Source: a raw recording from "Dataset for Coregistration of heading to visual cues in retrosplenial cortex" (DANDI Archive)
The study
Awake mice are head-fixed under a two-photon microscope in an air-floated circular chamber with visual cues on its wall. A motor turns the chamber and the mouse walks with the floor, so its heading relative to the cues changes while its head stays still. The collection was made to ask how retrosplenial cortex aligns the sense of heading with visual landmarks.

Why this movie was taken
It is one recording of many, from a session in which wall cues were swapped between recordings; whether the lights were on is not recorded. Female mouse SKKS089 (TITL-GCaMP6s, Slc17a7-Cre); excitatory cell bodies and neuropil express GCaMP6s, which brightens when a neuron fires. One grey fluorescence panel, 2.18 µm per pixel (about 830 µm across). 180 frames, 0.3 s apart, 0 to 53.7 s; each averages three raw frames, with 2x2 binning, light smoothing and fixed contrast, so brief events are blurred. No motion or bleaching correction. The chamber is still from 0 to 3.8 s, then turns at about 21 degrees/s to the end, back at the starting heading at 21.0 and 38.0 s. It is an unselected excerpt and may be uneventful.

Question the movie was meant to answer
Does fluorescence of individual cells or neuropil change when the chamber turns, and is any change related to heading or repeated across turns?

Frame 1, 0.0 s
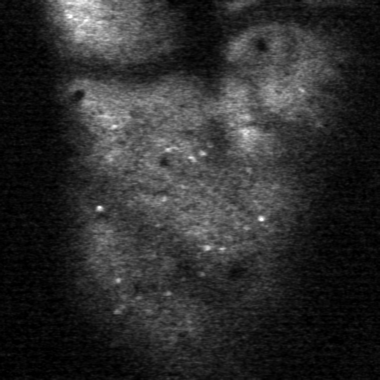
This is a patch of retrosplenial cortex in an awake mouse, where excitatory neurons and their tangled dendrites and axons (the neuropil) carry GCaMP6s. Spikes let calcium in and the sensor brightens, then fades over a second or more, so at 21 degrees/s even a brief burst would smear across tens of degrees of heading. From other work, this cortex combines head-direction signals, arriving largely through the anterior thalamus, with visual landmark input. Because the head stays fixed, turning the chamber supplies visual motion (if the lights are on) and walking cues but little vestibular drive. A heading-tuned cell should fire at the same heading on each turn, whereas a cell driven by movement or arousal need not.

The chamber is still now, so this frame is part of the baseline. Neuropil gives a diffuse, uneven glow, and about a dozen compact spots, roughly 10 to 20 µm across, are probably somata. One faint ring near the central group fits a cell whose nucleus excludes the sensor. Blood vessels, which lack GCaMP, probably make the broad dark bands and round holes. The brightest cells may be firing or may simply hold more sensor or resting calcium; one frame cannot tell.

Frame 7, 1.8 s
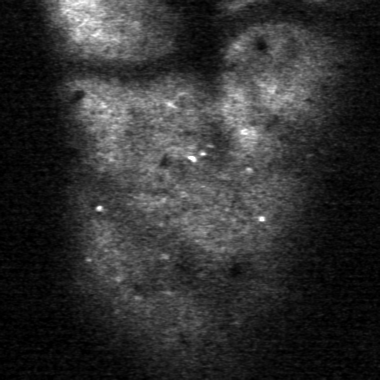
Single neurons change their firing independently while the chamber is still, so retrosplenial cortex has ongoing activity before any turn. In the central group, one soma brightens over most of the interval and ends clearly brighter, as expected if GCaMP6s builds up over repeated spikes. A short, elongated structure toward the upper vessel emerges from about 0.9 s, probably a dendrite or an obliquely cut cell body. Meanwhile, a neighbouring pair of somata in the lower centre fades into the neuropil, probably as calcium clears after earlier firing. The arc beside the central group loses more than half its signal by 0.6 s. Reported GCaMP6s half-decay times run from about 0.4 to 1.8 s depending on the mouse and expression [PMC4177405], so quick clearance could explain this without a focal shift.

The two brightest isolated cells stay bright, which fits sustained firing or high resting signal. Their steadiness, and a neuropil that has risen only a few percent by 1.8 s, argue against a field-wide cause. The active cells could prefer this starting heading or be firing spontaneously or with behaviour; only return passes can test that.

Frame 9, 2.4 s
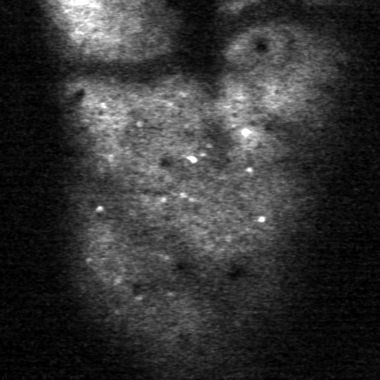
The neuropil brightens across the whole field while several more neurons become active, all with the chamber still stationary, so this recruitment cannot be a response to the turn. Neuropil signal peaks at 2.4 s, 8 to 19% above its starting level depending on the region. A shared drive to many dendrites and axons, perhaps a change in arousal or posture, would do this. A soma in the bright neuropil across the dark vessel band from the central group brightens strongly by 2.4 s, and another nearby brightens by 2.1 s and stays bright. Below the central group, one small spot strengthens at 2.1 s and two neighbours join it at 2.4 s. Such quick rises fit calcium entering during short spike bursts.

The main central soma stays bright, while its small companion dims in steps, so even adjacent cells differ. Fine dark spots, perhaps nuclei or capillaries, stand out more at 2.4 s, but only in proportion to the brighter neuropil around them, so they are weak evidence of refocusing. A small tissue movement is still possible, and the faint new spots are less secure as firing than the strong soma.

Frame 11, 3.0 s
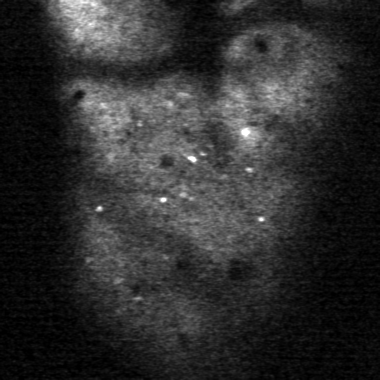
One neuron in the trio below the central group now fires strongly while its two neighbours do not follow, so the joint onset at 2.4 s has not become shared activity. Its soma brightens sharply by 2.7 s and stays bright at 3.0 s, as expected if a burst keeps calcium high or GCaMP6s is still holding the signal. This makes it a more secure firing cell than it looked before; the other two soften or fade. The soma across the vessel band and the main central soma stay bright, so their firing is either sustained or only slowly clearing.

The field-wide neuropil rise ends: by 3.0 s its signal has fallen back to within a few percent of the starting level, and some cells dim slightly with it. That is what a brief shared input would leave behind when it subsides. A small depth shift of the tissue is possible too, but the round vessel holes do not change measurably. The strong brightening of one cell against this general fall is hard to explain by movement alone. The chamber is still stationary, so this too is baseline activity.

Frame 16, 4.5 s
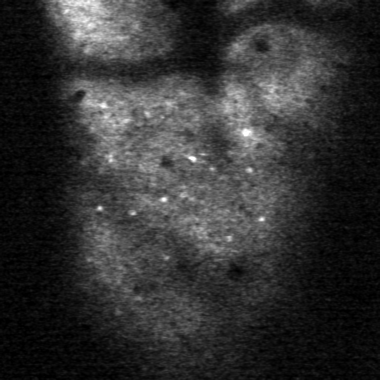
Within about 0.7 s of the chamber starting to turn, a few weak or quiet neurons brighten, the first candidate responses to movement. A small soma between the lower-left bright cell and the strongly firing member of the trio is absent at 3.9 s, faint at 4.2 s and clear at 4.5 s. Another in the lower neuropil and a third, fainter spot below the central group strengthen from faint beginnings. Rising over successive frames fits calcium building up in GCaMP6s during spiking, perhaps driven by walking, arousal or visual motion. The heading has changed only about 11 degrees, so tuning cannot be judged.

The neuropil also brightens by about a tenth across the field at 4.5 s. A similar rise occurred at 2.4 s with the chamber still, so this one need not be a response to the turn. Fine structure is briefly less sharp relative to the neuropil than in earlier frames, so some tissue displacement at motor onset is likely. The main bright somata persist, so the plane has not shifted far. The trio's active cell began to dim by 3.6 s, probably as calcium cleared, while the small soma right of the central group brightened before the turn. Neither change started with rotation.

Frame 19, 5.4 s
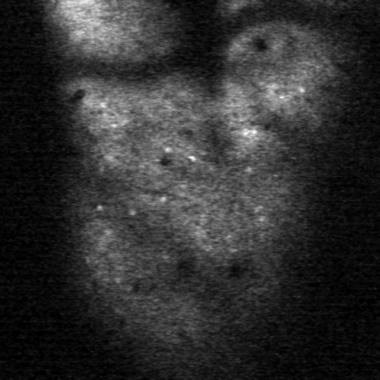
As the turn reaches about 30 degrees, the neurons that were bright at rest begin losing signal together while others switch on, the start of a change in the active set. The lower-left cell, the right lower cell, the trio's active member, the main central soma and the nearer soma across the vessel band all decline, losing about a third of their combined signal since 4.2 s. Each falls smoothly over successive frames, as expected if firing stops and calcium clears.

Across the vessel band there are two neurons about 20 µm apart. The nearer one, bright at rest, dims as the farther one brightens from 4.8 s, so at 5.4 s they appear as a close pair. A small soma beside the round vessel builds up through 5.4 s, as do two spots in the upper-right neuropil. The small cell near the lower-left cell dims only slowly from 4.5 s, which supports a real burst at onset.

Walking, arousal or visual motion at turn onset could silence one set and recruit another. A depth shift of the tissue could also swap which cells are seen and is not excluded, but it would not by itself give this gradual decay.

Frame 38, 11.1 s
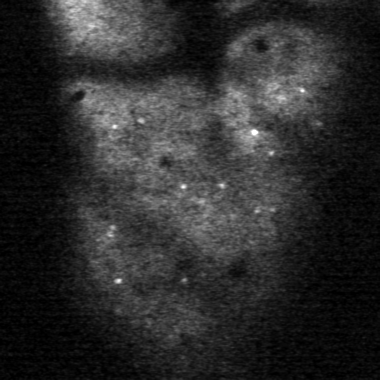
The set of active neurons turns over almost completely as the chamber sweeps from about 30 to 151 degrees past the starting heading. The cells that were bright at rest keep fading with half-times of about 1.1 to 1.8 s and are close to background by 9 s. That smooth decay fits GCaMP6s releasing calcium after firing stops, and the cells stay dark.

Other neurons replace them with staggered onsets. The farther soma across the vessel band, on by 5.4 s, stays bright. A soma just beside the right lower cell brightens at 5.7 to 6.0 s, as one far down the left side jumps up at 6.0 s. A soma below the central vessel and one in the upper-left neuropil follow at about 6.3 s. Another on the left is strongest from 8.1 to 10.2 s, and one right of the soma below the vessel builds to a peak near 10 s.

Different neurons firing in turn, perhaps with heading, would give this sequence, though walking or arousal could also recruit them. The tissue stays in register laterally to within about 1 µm, but its fine texture differs somewhat from before the turn, so a small depth change may share in the early turnover. Sustained neuropil change is not evident. If rotation continues the same way, these headings recur about 17 s later, when tuned cells should brighten again.

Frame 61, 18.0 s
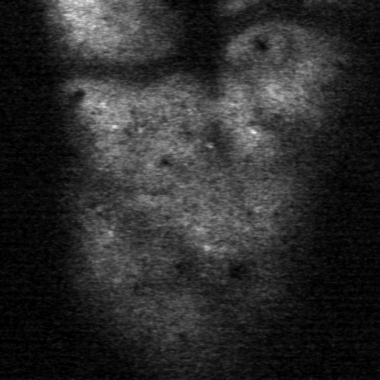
Many of the neurons that were bright earlier in the turn go quiet while one cell fires strongly, so the active set keeps changing as the chamber sweeps from about 151 to 296 degrees past the starting heading. The two somata below the central vessel fade from 12.3 s, the right one first, probably as calcium clears. The upper-left soma fades but partly returns at 14.7 s, and the small upper-right soma stays bright until about 14.4 s before fading by 16.8 s. A soma in the uppermost neuropil, beyond the dark vessel band, switches on abruptly at 12.6 s and declines slowly, as expected after a burst.

A soma just above the lower round vessel is weak at 12.3 s, bright by 15.6 s, strongest from 16.2 to 17.1 s and weaker at 18.0 s. This rise and fall against the general dimming best fits a spike burst, so it is a candidate for tuning near 250 to 270 degrees, allowing for GCaMP6s lag; a repeat near 34 s would support that.

The farther soma across the vessel band loses signal gradually from about 15 s, which fits slowing spikes. Reduced walking or arousal could contribute to the losses. The neuropil is about 5% dimmer than at 8 to 11 s, too small to separate activity from slow drift.

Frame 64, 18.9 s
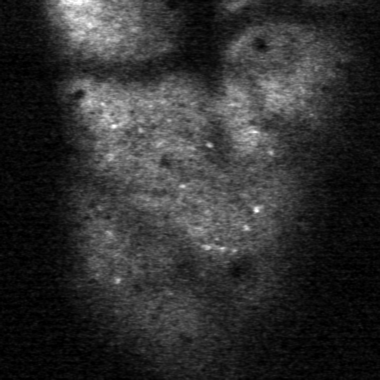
A scattered set of neurons lights up almost together as the chamber turns from about 296 to 315 degrees past the starting heading, unlike the staggered sequence earlier in the turn. By 18.6 s, two somata in the right lower neuropil, two neighbours of the cell above the lower round vessel and one far down the left side have brightened, several from little signal at 18.3 s. The brighter of the right-hand pair is the neighbour of the right lower cell that was bright at rest; that cell itself is still silent.

The neuropil rises by nearly a tenth at the same time, so shared drive from arousal, walking or a visual cue could recruit both the processes and these separated cells. Fine dark spots stand out a little more, mostly as expected from the brighter neuropil, which leaves only a small part that a depth shift might explain. The brighter right-hand soma keeps gaining signal through 18.9 s, the far-left one climbs in steps, and a central soma appears only at 18.9 s. These fit calcium building during spiking better than one abrupt shift. Heading tuning would predict their return near 36 s.

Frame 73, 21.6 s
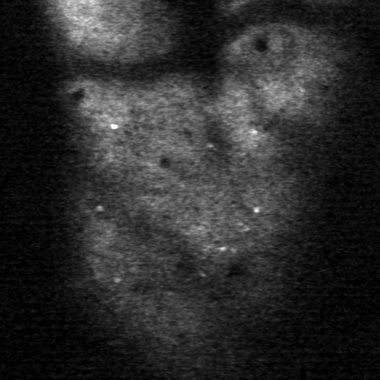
As the chamber passes back through its starting heading, one neuron fires strongly while several of the cluster from 18.6 s quiet down. The soma in the upper-left neuropil is moderate through 19.8 s, weak at 20.4 s, then brighter than before from 21.0 to 21.6 s. Its final rise, as other cells hold steady or dim, best fits a spike burst. A repeat near 38 s would support tuning.

The lower-left cell, bright at rest and dim for most of the turn, recovers from 20.7 s and is clear by 21.6 s, a possible return at the starting heading. The right lower resting cell and the main central soma do not return with it, so the resting pattern as a whole is not restored.

An upper-right soma is bright from 19.2 to 20.4 s and then fades steadily to about a third by 21.6 s, as expected from calcium clearance. The neighbour of the right lower cell stays bright throughout. The farther soma across the vessel band peaks near 20.4 s, but it has been visible at many headings, so this is weak evidence of tuning. The nearest neighbour of the cell above the lower round vessel peaks at 20.7 to 21.0 s. The central soma that appeared at 18.9 s lingers faintly to 19.8 s, which fits a small, decaying transient.

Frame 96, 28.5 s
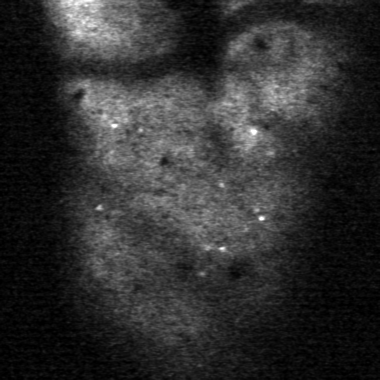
One neuron gives way to its close neighbour in the right lower neuropil as the second pass sweeps from about 13 to 160 degrees. The soma bright at 21.6 s recovers at 24.0 s after a dip, then fades over several seconds. The one about 22 µm away goes from faint at 24.0 and 26.1 s to bright at 27.3 and 28.5 s. Both are visible at once, so they are separate cells. The brightening one sits where the right lower cell was bright at rest, so a resting neuron silent for most of a turn has resumed firing, at a heading far from the starting one. Its rise fits GCaMP6s accumulating calcium during spiking. Tuning predicts its return near 44 to 45 s. The lower-left cell brightens at the start of this pass, sags from 24.3 s and recovers by 28.2 s.

Heading-matched repeats look weak. No soma farther down the left side is bright from 25.2 to 27.3 s, where one peaked a turn earlier, and none stays bright just below the central vessel. The upper-left soma stays bright across most headings, weakening its case for narrow tuning. A small soma beside it brightens at 24.0 s and fades over about 3 s, probably a burst. Above the lower round vessel, the two neighbouring cells differ: one is moderate from 24 to 26 s, while the one nearer the vessel is brightest near 28 s. The neuropil shows no clear sustained change.

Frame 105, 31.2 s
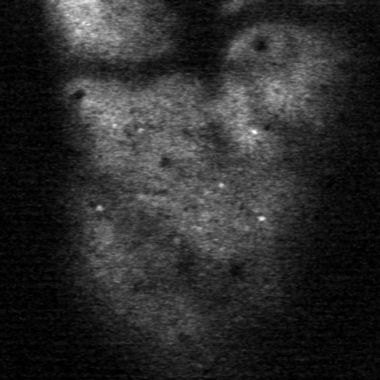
Neurons trade activity as the chamber sweeps from about 160 to 216 degrees on its second pass. The farther soma across the vessel band loses about a fifth of its signal from 30.3 s, which fits calcium clearing after firing slows. It also faded in the second half of the first pass, but that match is loose.

The neighbour nearer the lower round vessel, bright at 28.5 s, fades in steps and is almost lost by 31.2 s. It lies about 33 µm from the cell that peaked near 250 to 270 degrees on the first pass. That cell is only moderate at 28.5 s and weak by 31.2 s, so its tuning is still open and 34 s remains the test.

A central soma right of the one below the central vessel gains signal by 28.8 s, peaks at 30.0 s and then declines, probably a burst. It was active near 120 to 150 degrees on the first pass, so this is at best a loose match. The right lower soma dips at 29.4 s and recovers by 31.2 s. The small neighbour of the upper-left soma rises over 0.9 s to a peak at 29.4 s and decays over the next second or two, the shape of a calcium transient. The neuropil shows no clear sustained change.

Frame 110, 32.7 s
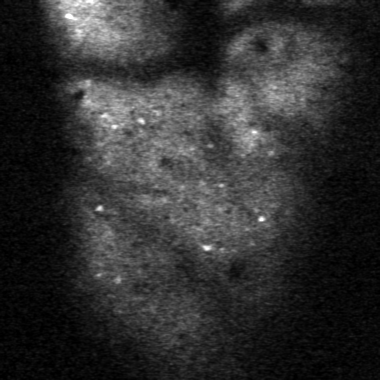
The neuron just above the lower round vessel starts signalling again as the chamber sweeps from about 216 to 248 degrees on its second pass. Its soma is weak until 31.8 s, almost lost at 32.1 s, and brightens steeply from 32.4 to 32.7 s, as expected if calcium builds during a burst. It is the cell that brightened by 15.6 s, so it has returned at nearly the same heading one turn later, the best match so far. It was also moderately active near 65 to 105 degrees on this pass, which argues against narrow tuning.

Other cells brighten around it: one above the upper vessel by 31.8 s, a pair far down the left side from 32.1 s and several in the upper-left neuropil at 32.4 to 32.7 s. The neuropil brightens slightly with them, so shared arousal could be recruiting them. In the upper left, one soma vanishes as another about 20 µm away appears within one frame, while their neighbour stays put. Brief tissue movement may share in that swap, but the fine dark spots sharpen no more than the brighter neuropil predicts. The bright right lower soma holds steady, and the neuropil shows no clear sustained change.

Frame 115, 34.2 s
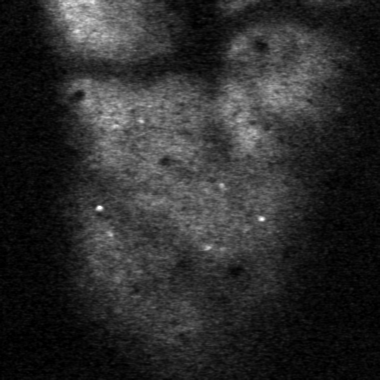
The cell just above the lower round vessel winds down as the chamber sweeps from about 248 to 279 degrees, giving the tuning test a fairly good result. Its soma is brightest at 32.7 to 33.0 s, then dims in steps to about half by 34.2 s, as expected if firing slows and GCaMP6s clears. It was again active over overlapping headings and again faded toward 280 to 300 degrees, peaking roughly 10 to 20 degrees earlier than on the first pass. Its moderate signal earlier on this pass still suggests loose tuning at most.

Other neurons follow different courses. A soma below the lower-left bright cell emerges at 33.0 s, peaks by 33.6 s and fades, probably a brief burst, while the bright cell itself strengthens from 33.6 s. A central soma brightens from 33.0 to 33.6 s, then dims. In the upper-left neuropil, the cell that appeared at 32.7 s peaks at 33.0 s and decays steadily, which supports a burst rather than refocusing.

The farther soma across the vessel band flickers but ends dimmer, consistent with slowing spikes plus frame noise. The right lower soma and the neuropil stay nearly steady.

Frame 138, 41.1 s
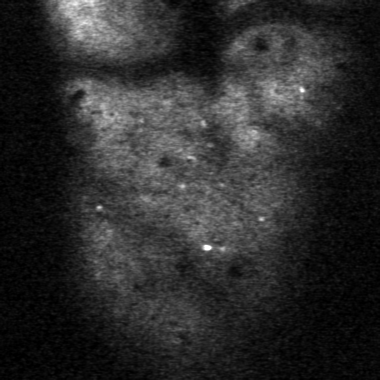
Several retrosplenial neurons fire in overlapping sequence as the chamber sweeps from about 279 degrees, through the starting heading, to about 66 degrees. The main central soma beside the central vessel, bright at rest and silent since early in the first turn, is absent at 34.2 s, brightest near 36.6 s, then fades gradually to 41.1 s. This slow decline fits GCaMP6s clearing as firing wanes. A central soma below it peaks near 36.3 s and fades too, while its left neighbour is clearest at 39.6 s. An upper-right soma appears at 39.6 to 39.9 s.

The cell just above the lower round vessel brightens again at 35.4 s and, after a dip at 37.8 s, stays very bright to 41.1 s, at or near the display limit. It now fires across much of the circle, so narrow tuning is unlikely. Its neighbour nearer the vessel rises from 37.8 to 38.7 s, then eases.

Other predictions fare weakly. A faint far-left soma appears near 36 s, but it is about 45 µm from the one that lit up near 18.6 s. The upper-left neuropil shows only a brief pair near 38 s. The right lower and lower-left cells end dimmer, but they decline gradually and not in step with the dip at 37.8 s, so depth movement is not needed. The neuropil shows no clear sustained change.

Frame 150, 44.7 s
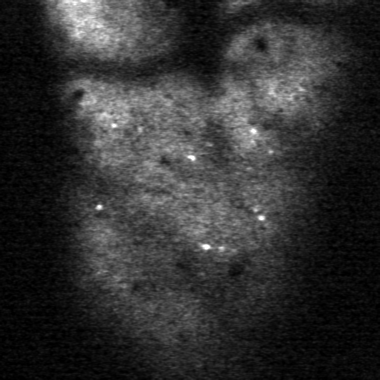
Neurons trade activity again as the chamber sweeps from about 66 to 142 degrees on its third pass, with one loose match to the turn before. The right lower soma is weak at 42.3 s and bright by 44.1 to 44.7 s, with its fainter upper neighbour reappearing. This fits the return predicted near 44 to 45 s, but the cell was also bright past 210 degrees on the second pass, so any tuning is broad.

The upper-right soma fades from 43.5 s, probably as calcium clears. The main central soma ends much brighter, but it dips at 43.5 s together with the lower-left and right lower cells. All three belong to the set that was bright at rest, so a shared input is possible, as is brief movement, though the surrounding texture does not blur. The farther soma across the vessel band begins rising by 44.4 s and, like an upper-left one, is clear at 44.7 s, when the neuropil also brightens. A shared drive could explain that better than refocusing.

The cell above the lower round vessel stays very bright throughout, at the display limit, with only a slight dip at 44.7 s; this is further evidence against narrow tuning. The neuropil rise is brief so far.

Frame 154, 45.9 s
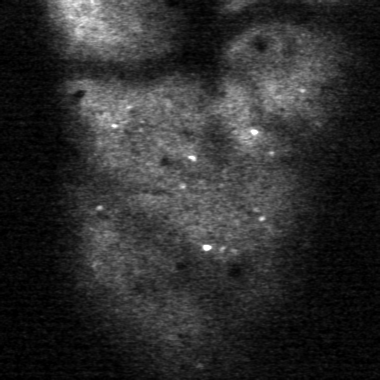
A brief field-wide neuropil rise accompanies several newly active cells as the chamber sweeps from about 142 to 167 degrees on its third pass. The neuropil peaks near 45.0 s, about a tenth above its usual level, and has fallen back by 45.9 s. A soma below the central vessel and a small upper-right soma brighten at 45.0 s and then persist or fade slowly. The farther soma across the vessel band climbs frame by frame and holds its brightness, which supports a burst over brief refocusing for its appearance at 44.7 s. Shared input, perhaps a moment of arousal, could recruit cells and neuropil together.

The cell above the lower round vessel stays very bright. It was only moderate near 158 degrees one turn earlier, when its neighbour was the bright one, and weak there on the first pass, so activity here is not a heading match. The main central soma declines over about a second and is bright again at 45.9 s; both steps are within reach of calcium clearing and a new burst, although movement could contribute. The lower-left cell dims more gradually, consistent with calcium clearing.

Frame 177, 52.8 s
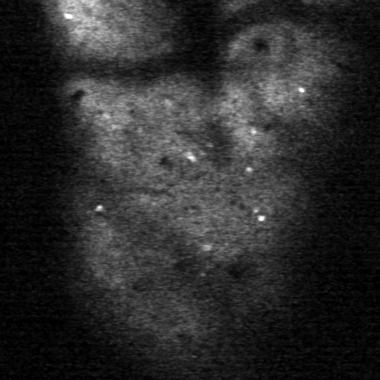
One neuron quiets and others become active as the chamber sweeps from about 167 to 313 degrees on its third pass. The cell above the lower round vessel stays very bright through about 51 s, near 275 degrees, then declines to weak at 52.8 s, as expected if firing slows and GCaMP6s clears. It also dimmed over roughly 255 to 300 degrees on both earlier passes, after very different stretches of activity, and it does not repeat its brightening near 303 degrees. That leaves a loose match at best.

An upper-right soma brightens within a frame at 48.9 s and stays bright, while one in the uppermost neuropil, beyond the dark vessel band, appears at 51.0 s and persists. Both probably reflect sustained spiking. The uppermost one was also active in the second half of the first pass and near 220 to 260 degrees on the second, a loose overlap. The small soma right of the central group and the central cell's companion, both bright before the turn, regain signal from about 47 s, so much of the resting set is firing again while the chamber still rotates.

Around 49.2 s the right lower and central-vessel somata reach a low after falling for up to a second, and recover by 50.4 s. A central soma brightens at 48.9 s and fades over about a second, like a burst. The texture does not change then, so a depth shift is possible but unneeded. The neuropil shows no clear sustained change.

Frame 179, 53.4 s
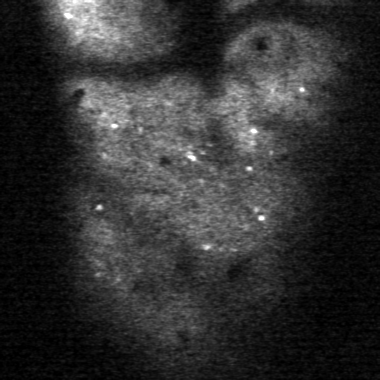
A neuron in the upper-left neuropil becomes bright within one frame as the chamber reaches about 326 degrees on its third pass. Its soma is weak at 53.1 s and compact and bright at 53.4 s, as a strong burst could produce. The neuropil brightens across the field at the same moment, so a shared drive such as arousal is a good candidate. The farther soma across the vessel band had been losing signal for more than a second, as calcium clearance allows, and it too rises at 53.4 s, with the neighbour of the right lower cell. A small tissue movement cannot be excluded, but the fine texture is no sharper than the brighter neuropil predicts.

The cell above the lower round vessel also regains some signal, with faint spots beside it. A scattered set lit up near 313 degrees on the first pass, again with a neuropil rise, but its members match poorly.

The right lower, lower-left and central-vessel somata hold nearly steady. Over the recording, individual cells changed often, but none showed a convincing heading-locked repeat across turns.

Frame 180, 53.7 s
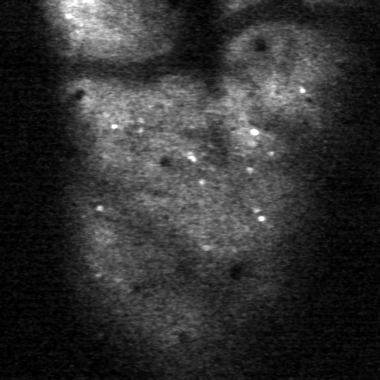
A central neuron starts to signal as the recording ends, near 332 degrees on the third pass. Its soma, below the one beside the central vessel, strengthens over the last two frames to become compact and bright, while the farther soma across the vessel band and a cell beside the upper-left one also gain signal. Rapid calcium entry during bursts could do this. The neuropil stays about a tenth brighter than a second earlier, so the shared drive suggested at 53.4 s probably continues; brief tissue movement remains possible.

This soma is not the central cell that peaked near 36.3 s or the one that appeared at 18.9 s: it lies about 40 µm from both. It was itself active from 48.9 to 49.8 s, near 230 to 250 degrees, and silent at this heading on the earlier passes. It therefore gives no sign of a heading repeat.

The upper-left soma stays bright, slightly favouring a real burst, whereas the cell above the lower round vessel dims again. The right lower soma holds steady.

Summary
Excitatory neurons in retrosplenial cortex are thought, from other work, to combine head-direction and visual landmark signals. Here GCaMP6s reports their spiking with a lag, against a neuropil glow that pools many processes.

A sparse set of cells was already active while the chamber was still, with a brief neuropil rise at 2.4 s. Soon after rotation began, those cells faded together with half-times of about 1.1 to 1.8 s, as GCaMP6s would after firing stops. A different set replaced them in staggered order from about 5 to 10 s. This was the sharpest change of population pattern in the recording.

Resting cells then returned one by one while the chamber still turned: the lower-left cell from 20.7 s, the right lower cell by 27 s, the main central soma from about 35 s. The cell above the lower round vessel was very bright from about 36 to 51 s and weak by 52.8 s. Neuropil showed short field-wide rises of about a tenth, also near 4.5, 45 and 53.4 s, but no clear sustained change.

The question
The movie answers partly. Individual cells do change when the chamber turns. Cells also change before it, and one onset cannot prove cause, but four of six recordings compared, including this one, had their sharpest population change at 5.1 to 6.3 s, soon after turn onset at 3.9 s. A small depth change at onset may contribute. Neuropil rises occurred both before and during rotation, so they are not specific to it.

No convincing heading-locked repeat appeared. The cell above the lower round vessel was active near 230 to 270 degrees on all three passes and dimmed over roughly 255 to 330 degrees, but on later passes it was active at many other headings too. Across the population, patterns did not recur after 360 degrees. The same comparison in another recording of this mouse, with identical cues on opposite walls, showed recurrence about every 160 to 180 degrees, so it can find repeats. Fewer than three turns, uncorrected depth movement and unknown lighting leave weak tuning possible and landmark control untested.

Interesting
1. The resting set goes silent at turn onset, yet returns cell by cell 17 to 40 s later with the chamber still turning. That fits neither a simple stillness code nor the starting heading, since several cells skip the first return. A changing behavioural state or adaptation to rotation could explain it. Confidence is high in the swap, low on cause. Repeated starts at different headings, with pupil and walking recorded, would test this.

2. Close neighbours do opposite things. Two cells about 20 µm apart across the vessel band exchange at turn onset, two about 22 µm apart in the right lower neuropil exchange by about 27 s, and two about 33 µm apart above the lower round vessel differ at 28.5 and 41.1 s. They may receive different inputs. Confidence is high that they are separate cells. Separate traces over many turns would show whether the pairings are consistent.

3. Brief neuropil rises coincide with scattered cells lighting up, near 2.4, 18.9, 45 and 53.4 s. Arousal is a candidate, but nothing here measures it, and brain movement could add to it. Confidence is moderate. Pupil tracking, and a co-expressed calcium-insensitive red marker that only movement should change, would separate these.

